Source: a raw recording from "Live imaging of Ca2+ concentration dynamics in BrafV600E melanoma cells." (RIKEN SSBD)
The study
The authors ask what triggers Ca2+ transients in mouse tumour cells, used as a proxy for prostaglandin E2 secretion. One part compares cultured parental and Tbxa2r-knockout (no thromboxane A2 receptor) melanoma cells, filmed in sequence in six dishes as medium and then thromboxane receptor agonists were added.

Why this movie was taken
It is a control recording, parental line with medium only. Serum-starved BrafV600E mouse melanoma cells express the calcium sensor GCaMP6s; wide-field fluorescence, 40x. Left: GCaMP6s in grey (brighter when cytosolic Ca2+ rises), fixed contrast for the dish, gamma 0.7. Right: dF/F of the same field, black (0) through red and yellow to white (1 or more). F is each pixel's 20th percentile over the movie, background included, and field-wide brightness changes were subtracted, so a rise lasting the whole movie is not shown, while movement and focus shifts are. 19 frames about 10 s apart (4 s exposure), 0 to 180 s; brief events can be missed or blurred. 0.568 µm per pixel; binned 5 x 5 and lightly smoothed. The moment of addition is not recorded (inferred: around the start).

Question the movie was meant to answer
What does Ca2+ do in parental cells when only medium is added, as a comparison for the agonists?

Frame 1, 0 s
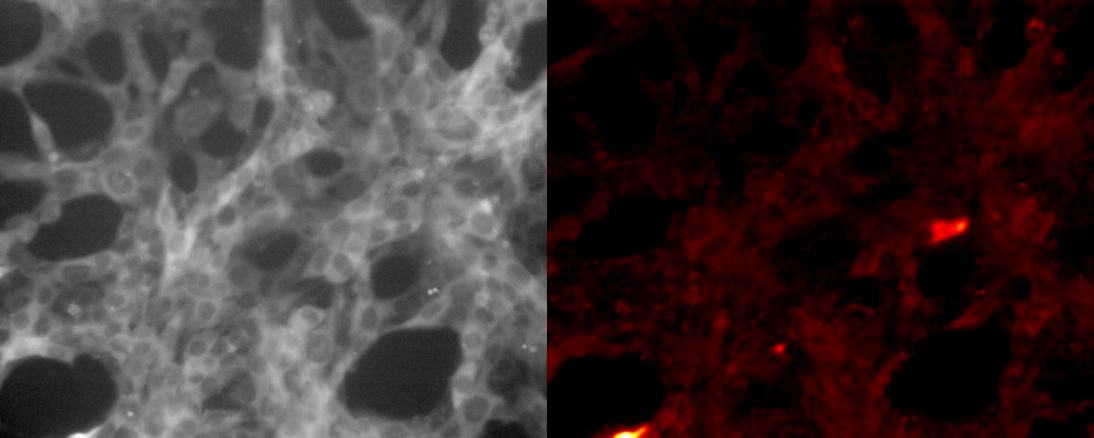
These are BrafV600E mouse melanoma cells in a nearly continuous, partly overlapping sheet with cell-free gaps. GCaMP6s fills the cytoplasm and is dimmer in many nuclei, so cells appear as rings. Resting brightness differs between cells, but this also reflects sensor level and cell thickness, so it is not a measure of Ca2+.

At rest, pumps keep cytosolic Ca2+ near 100 nM. In other cells, the thromboxane receptor acts through Gq and phospholipase C: IP3 opens ER channels, and Ca2+ floods the cytosol until pumps clear it. Raised Ca2+ can also recruit cytosolic phospholipase A2, which frees arachidonic acid for prostaglandin E2 synthesis, hence its use as a proxy. With medium alone, this dish tests how much Ca2+ activity arises without added agonist, whether spontaneously or from fluid disturbance; routine medium changes can make cultured cells release ATP (PMC5610203).

Most of the sheet shows only weak, diffuse dF/F. Three places stand out. One cell bordering a gap right of centre is clearly elevated along its body, strongest at one end. A brighter source sits beside the large gap at the lower edge. A compact spot about 5 µm across lights up among the small rounded cells in the lower middle, as a local release or entry site might. These are probably isolated Ca2+ transients already under way; their onsets precede the recording, so none can be tied to the addition, and movement remains possible until their decay is seen.

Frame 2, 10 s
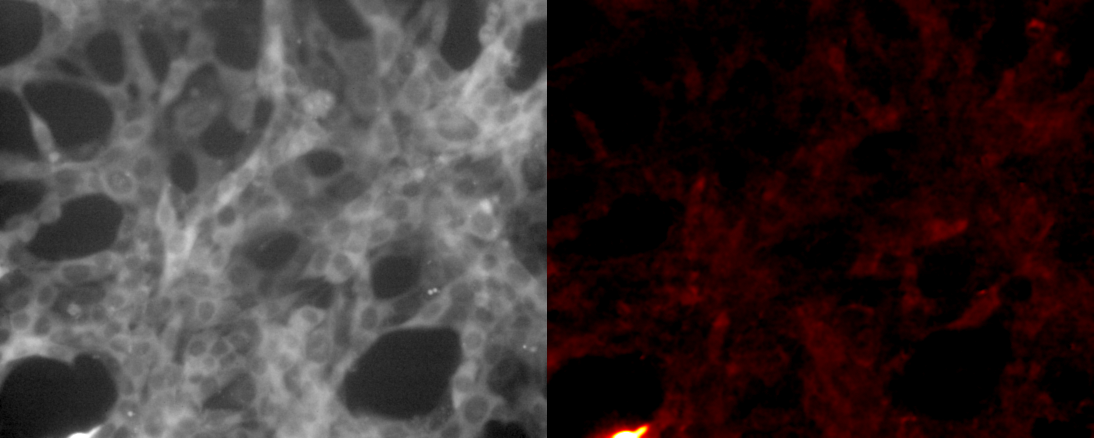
The cell bordering the gap right of centre is clearing its Ca2+. Its dF/F has fallen to about a third within one 10 s interval, while its outline stayed in place, and it still stands out from its surroundings. That favours a real Ca2+ transient over movement. ER and plasma-membrane pumps are probably removing the ion as release or entry subsides; GCaMP6s unbinds Ca2+ within seconds at most, so it should add little delay at this sampling. The compact spot in the lower middle has vanished altogether, so it was a flash shorter than the sampling can follow.

The cells touching the clearing cell show no rise, so there is no sign of a wave passing through gap junctions or released ATP, although a very brief one could be missed. Across the gap, the slender wedge-shaped cell between it and the larger gap below is weakly elevated along its whole body, probably a small transient of its own that began by 0 s.

The source at the lower edge grows further and saturates more of the dF/F scale, and it is also bright in the raw GCaMP6s. A strengthening Ca2+ rise is likely, but the field edge cuts the cell off, so movement remains possible. The rest of the sheet shows only the diffuse signal, with no coordinated response.

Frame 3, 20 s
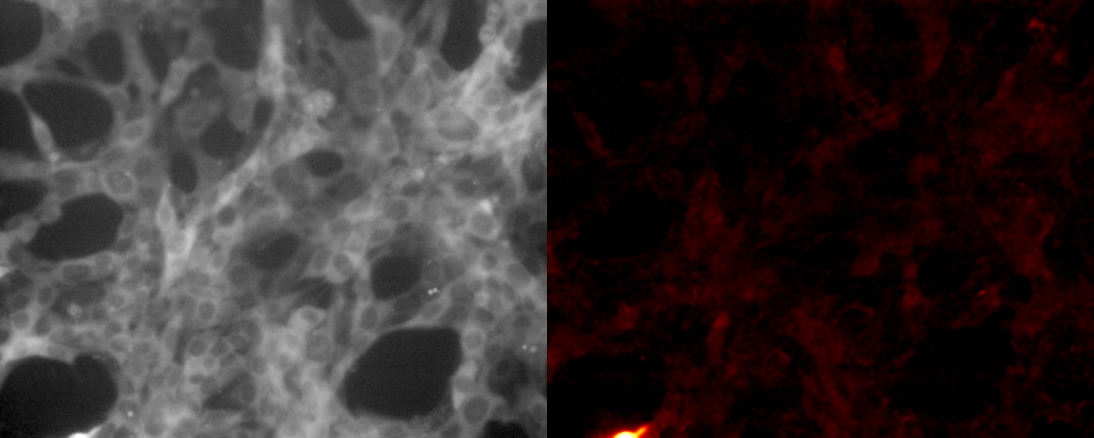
The parental cells are settling back to rest. The opening cell on the upper rim of the gap right of centre, still partly elevated at 10 s, has now reached the level of its surroundings, so its whole recovery took about 20 s or less from the first frame. The wedge-shaped cell between that gap and the larger one below has fallen too, though a little signal remains at one end. Both cells stay in place in the raw GCaMP6s, so falling cytosolic Ca2+ is more likely than movement. Pumps have probably returned most of the Ca2+ to the ER or out of the cell. No neighbour picks up a clear rise as they fade, so there is still no evidence of a spreading signal.

The source at the lower edge remains strong but has passed its peak, falling by about a fifth since 10 s. If it is a cell, its elevation outlasts the transient in the opening cell, which could mean larger release or longer Ca2+ entry; movement at the cut-off edge is not excluded. Faint differences elsewhere are too small to call events.

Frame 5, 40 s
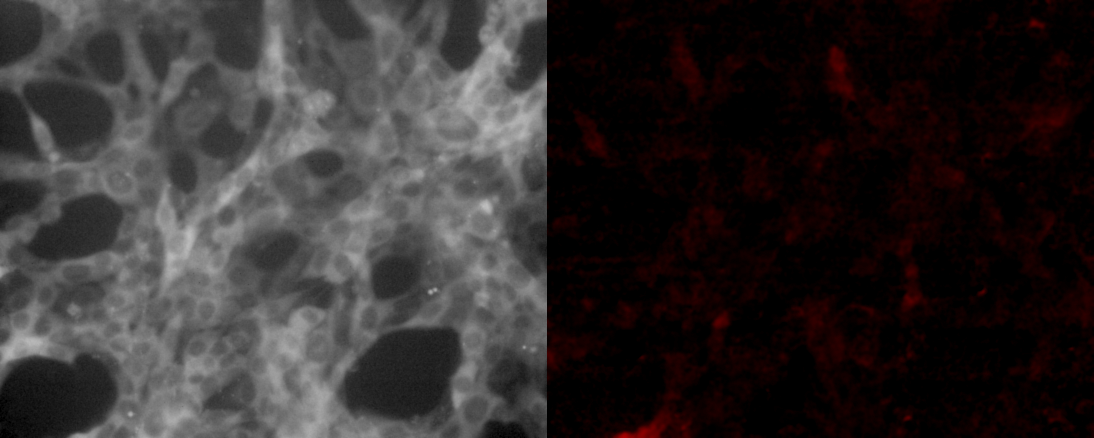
The strong Ca2+ elevation at the lower edge is now ending. Its dF/F shrinks by 30 s and is only weak at 40 s, and the bright GCaMP6s source beside the large gap has almost gone, while that gap's rim stays in place. A rise and decay without visible displacement favours a Ca2+ transient lasting tens of seconds, probably closed by ER and plasma-membrane pumps. Movement across the field edge is still possible. A faint residue reaches into the adjoining sheet, too weak to show spread to a neighbour.

Elsewhere, one elongated cell in the upper middle brightens modestly by 40 s, and a thin strand between gaps to its left does so from 30 s. Both are far from the edge source and could be small spontaneous rises. The diffuse signal across the sheet dims further, and the raw image dims with it even in the cell-free gaps, which have lost about a quarter of their brightness since 0 s. At least part of this fade is therefore a change in light or background rather than Ca2+ relaxing in the cells. No coordinated response appears.

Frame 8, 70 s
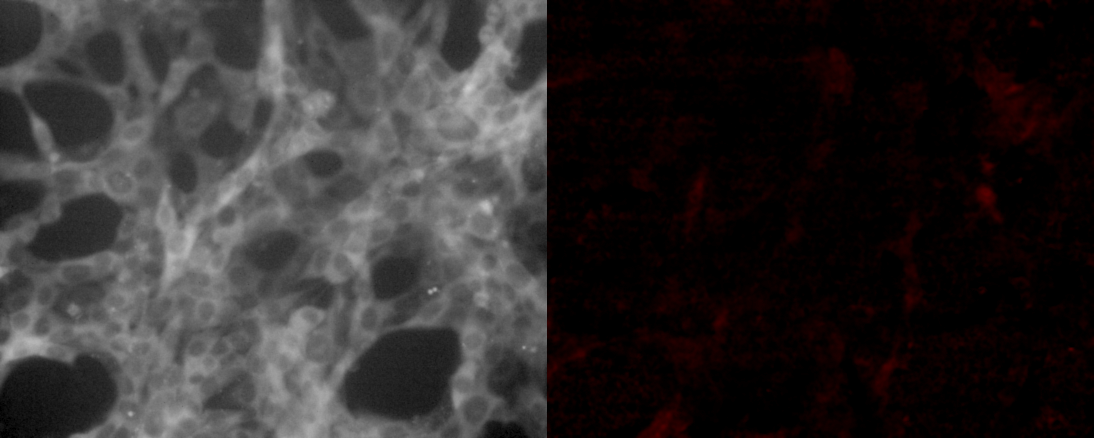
The parental cells keep producing small, local Ca2+ rises, mostly well below the opening transients. The strongest is a compact spot at the lower end of the elongated cell in the upper middle, which appears at 50 s and is gone by 60 s, while the rest of the cell changes little and then dims. This could be a brief local ER release or Ca2+ entry, but a single sample cannot exclude a moving process. The strand between gaps to its left has faded. Beside the vanished lower-edge source, however, a band of slender cells stays weakly elevated through 70 s, outlasting it, so these cells may be clearing a small rise of their own.

In the dense sheet on the right, a slender cell or process strengthens steadily from 50 to 70 s, mostly at one end, without visible displacement, so a slow, weak Ca2+ rise is likely. Above it, a broader patch across the thick, overlapping cells grows from 60 s. That could be several cells rising weakly together, but a slight focus change there is equally plausible. No front travels between the two areas, and the rest of the sheet stays near baseline.

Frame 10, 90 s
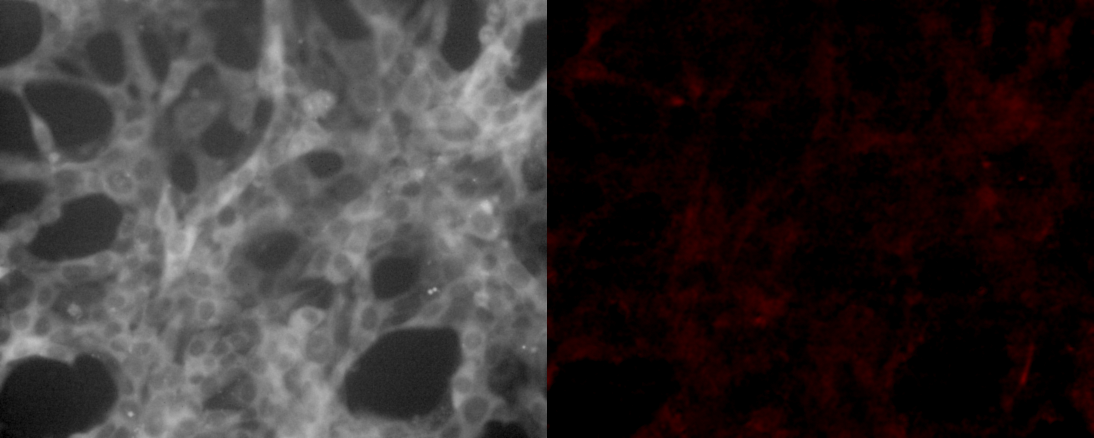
The slow, weak Ca2+ rise in the slender cell or process of the right-hand sheet is now easing. Its dF/F peaks at about 80 s and is lower by 90 s without visible displacement, so pumps are probably overtaking a small release or influx. A cell or cell group just below and to its right rises at 80 s and is fading into its surroundings by 90 s. That delay could reflect local signalling between neighbours, but with no signal seen crossing between them, two independent small events fit as well. Far away, a compact spot beside a small gap in the upper left appears by 90 s, too small to separate local Ca2+ from a moving process.

The patch over the thick cells above persists and loses its borders, while by 90 s a faint elevation covers much of the sheet. The dF/F leaves the gaps dark, but in the raw image they brighten too, by more than a quarter since 60 s and proportionally more than the cells. A change in light or background therefore accounts for at least part of this signal, and it is not evidence of a coordinated Ca2+ response. A thin streak along cells beside the large lower-right gap strengthens by 90 s; its narrow shape makes slight edge movement as likely as Ca2+.

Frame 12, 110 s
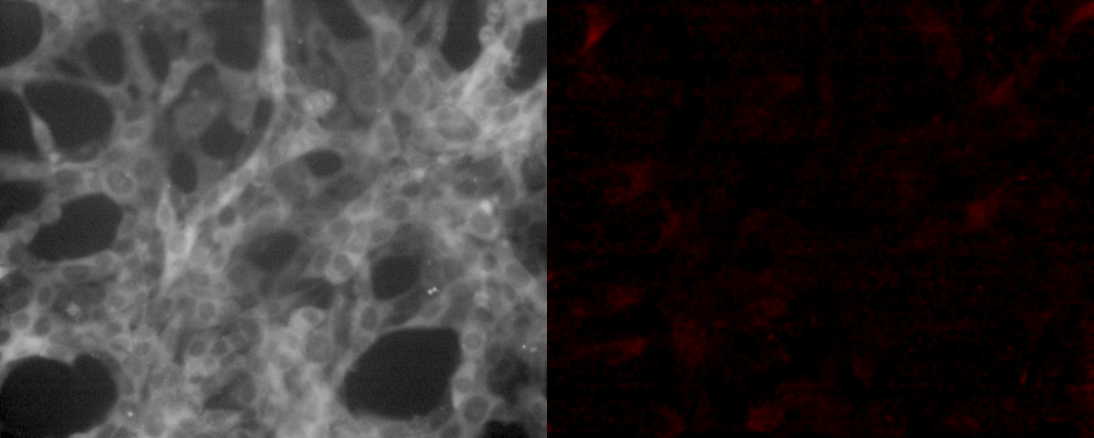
The sheet-wide signal is fading rather than building into a shared response. The faint elevation that covered most cells at 90 s thins at 100 s and is largely gone by 110 s, leaving scattered weak patches. The cell-free gaps dim in step in the raw image, so a passing change in light or background explains much of this; a small shared Ca2+ rise beneath it cannot be excluded. The broad patch over the thick right-hand cells also breaks up, leaving a weak band along an oblique cell bundle. The streak beside the large lower-right gap fades too, so its nature remains open.

The cell strand between gaps in the upper left corner strengthens by 100 s and holds at 110 s, making it the clearest local rise here, while cells along the upper rim of the lower-left gap become weakly elevated. No clear displacement accompanies these changes, so small spontaneous Ca2+ rises are possible, though slight shifts at such edges would look similar. They are far apart, with no signal travelling between them, and none approaches the opening transients.

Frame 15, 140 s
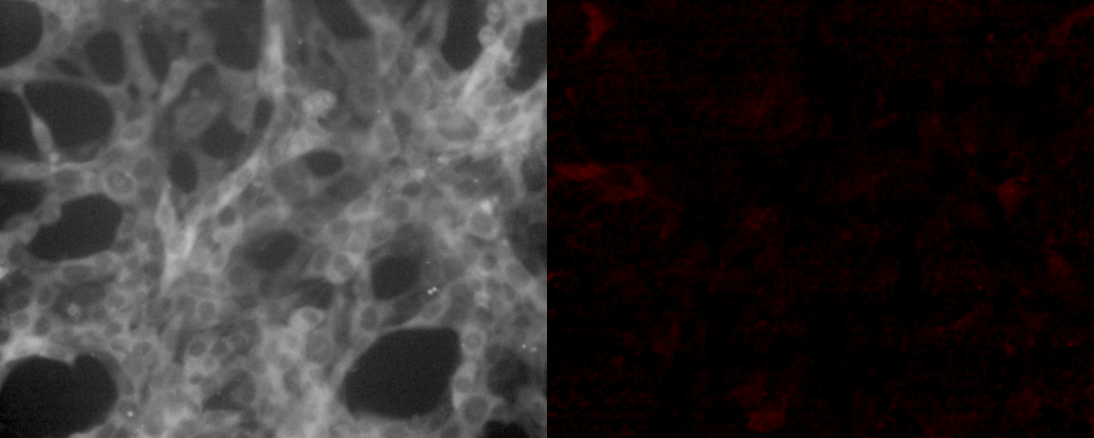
The strongest and longest rise in this interval belongs to the cell strand in the upper left corner, which spreads along its length at 120 s, holds through 130 s and declines by 140 s. It brightens in place in the raw GCaMP6s, so a slow Ca2+ elevation lasting some 40 s is likely.

In the right-hand sheet two weaker rises are abrupt and brief. At 120 s a spindle-shaped cell beside the gap at the right edge lights up along much of its length, and so does the slender wedge-shaped cell just above the large lower-right gap, the same cell that was weakly elevated in the opening frames. The second has largely faded by 130 s, the first by 140 s. Both stay in place, so short release or influx followed by pump clearance is likely, although slight edge movement remains possible. Cells between them show no matching rise, so their shared timing may be coincidence. The return of activity in the wedge-shaped cell suggests that some cells fire repeatedly.

Another wedge-shaped cell, above the spindle cell, rises at 130 s and is still weakly elevated at 140 s, with no front seen linking the two. The cell bridge above the mid-left gap has been elevated since 130 s. Activity stays scattered and weak, without a coordinated response.

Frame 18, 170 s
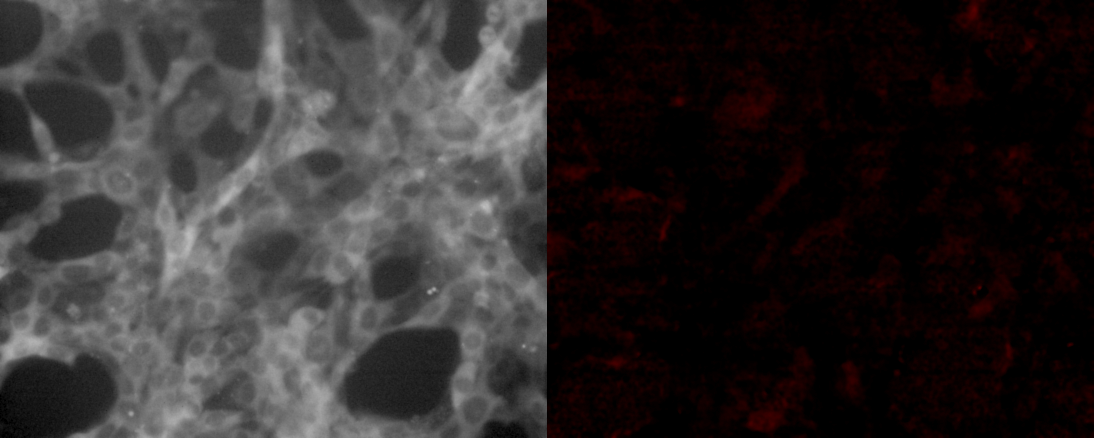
Most parental cells remain near baseline, with brief local Ca2+ activity that does not recruit the sheet. The strongest is a compact spot at the lower edge, which flashes at 150 s, falls to about a third by 160 s and is gone by 170 s. It reaches the level of the brighter early spots, but the field edge cuts it off, so it cannot be assigned to a cell. The slender wedge-shaped cell above the large lower-right gap rises weakly at 160 s, about 40 s after its last rise, and stays up at 170 s, so repeated release or entry in one cell is likely. The compact spot beside the small gap in the upper left also reappears at 160 s. The wedge-shaped cell above the spindle cell fades, probably as pumps restore resting Ca2+.

The signal in the bridge above the mid-left gap narrows onto the gap's upper rim, while a thin streak strengthens along its right rim by 170 s. Both margins creep into the gap by roughly half a micrometre, so at least part of this signal is movement. A rounded cell beside an upper-middle gap continues a gradual brightening, and the long oblique cell bundle below it brightens weakly from 160 s. Slow Ca2+ rises are possible, but so is slight focus drift in thick cells; no front links them. Nearly three minutes in, no coordinated response has appeared.

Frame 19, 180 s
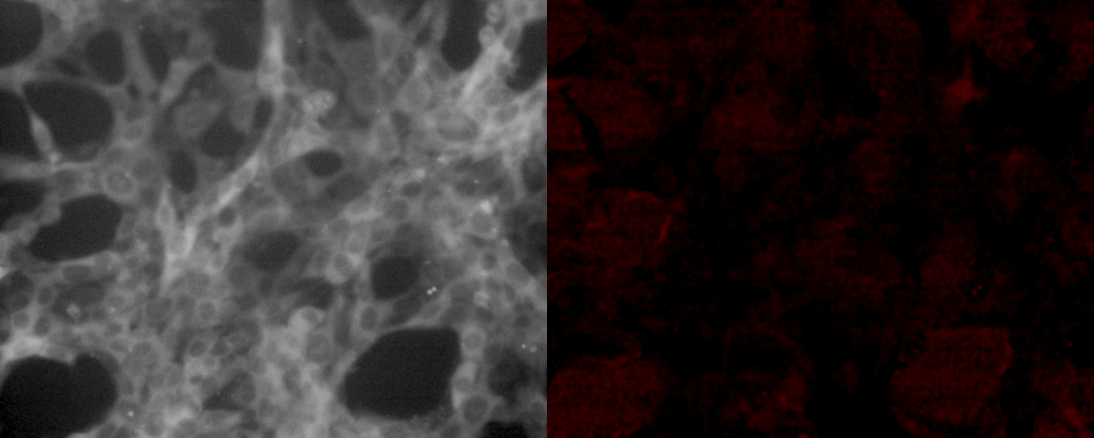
One parental cell in the upper part of the right-hand sheet probably starts a Ca2+ rise as the recording ends. Its star-shaped body and a thin process reaching upward stand out in dF/F at 180 s, where there was only a weak patch at 170 s. Release from the ER or Ca2+ entry could fill a whole cell this quickly, but with no later frame to show decay, a shift in shape or focus remains possible. Its neighbours show no matching rise.

The oblique cell bundle fades back, while the streak on the gap's right rim persists, still more like margin movement. The broad new signal is not a cell response: it fills the cell-free gaps, which in the raw image are at their dimmest, so it is left over from subtracting a field-wide dimming. It is added most to dim areas, so the rounded cell's continued elevation can no longer be trusted.

Over three minutes with medium alone, these cells show scattered, mostly weak and unsynchronised Ca2+ activity, a low baseline for judging the agonists.

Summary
In these melanoma cells, cytosolic Ca2+ reflects a balance between entry or ER release and pumps that return it to the ER or outside; GCaMP6s reports that balance. In other cells, thromboxane receptors raise Ca2+ through Gq, phospholipase C and IP3; no agonist was added here.

At 0 s one cell bordering a gap right of centre was strongly elevated; it fell to about a third by 10 s and to baseline by 20 s. A compact spot in the lower middle was bright only at 0 s. A source cut off by the lower edge grew at 10 s, began to fall at 20 s and was weak by 40 s, probably another Ca2+ transient. Later activity was local and mostly weak: single-site flashes at 50 s and, at the lower edge, 150 s; a slender cell on the right (peak near 80 s); a strand in the upper left corner (100 to 140 s); a spindle-shaped cell at 120 s; and probably a star-shaped cell at 180 s. One wedge-shaped cell above the large lower-right gap rose at 0 to 10, 120 and 160 to 170 s. Some edge signals are movement: the mid-left gap's margins crept inward. No wave crossed the sheet. The diffuse signal over cells faded early and returned briefly at 90 s, but the raw brightness of the gaps changed with it, so much of it is not Ca2+. At 180 s the signal in the gaps is left over from subtracting a field-wide dimming.

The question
With medium alone, parental cells show sparse, unsynchronised Ca2+ activity and no visible coordinated response. The movie answers this partly. The 0 to 20 s frames show the clearest single-cell transient, and 0 to 40 s the lower-edge event; 110 and 140 s show how weak later activity is. However, the strong opening events were under way at 0 s and the addition time is not recorded, so I cannot call them spontaneous or disturbance-evoked. A recording of parental cells before any addition (WT1_pre) also shows strong single-cell transients, so medium is not needed to explain them. Field-wide subtraction could hide a uniform rise, and 10 s sampling could miss brief events. This is one dish, and any difference from agonists needs those recordings.

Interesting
1. The largest events and the highest diffuse signal over cells come at the start, which could suggest a fading response to fluid disturbance. The diffuse fade also occurs in the WT1_pre recording with no addition, and here the cell-free gaps dim too, so illumination or background is a better explanation for much of it. A disturbance response in the few strong cells remains possible; confidence is low. Record before addition, compare gentle and forceful delivery, and block ATP signalling with apyrase.

2. The elevated cell beside the right-centre gap recruits no visible neighbour, despite the near-continuous sheet. Ca2+ signals may be poorly shared through gap junctions or released ATP. I am fairly sure no strong, lasting spread occurred, but not of weak coupling. Uncage IP3 in one cell while imaging faster, and test dye transfer.

3. The wedge-shaped cell above the large lower-right gap rises three times, and a compact spot in the upper left appears at 90 s and again at 160 s, while most cells stay quiet. Some cells or sites may be prone to repeated release or entry. Confidence is moderate for repetition in the cell and low for the spot, which could be a moving process. The rise shared with the spindle-shaped cell at 120 s may be coincidence. Test event timing and repetition per cell against shuffled traces in longer, faster recordings, with ER stores emptied or Ca2+ entry blocked.

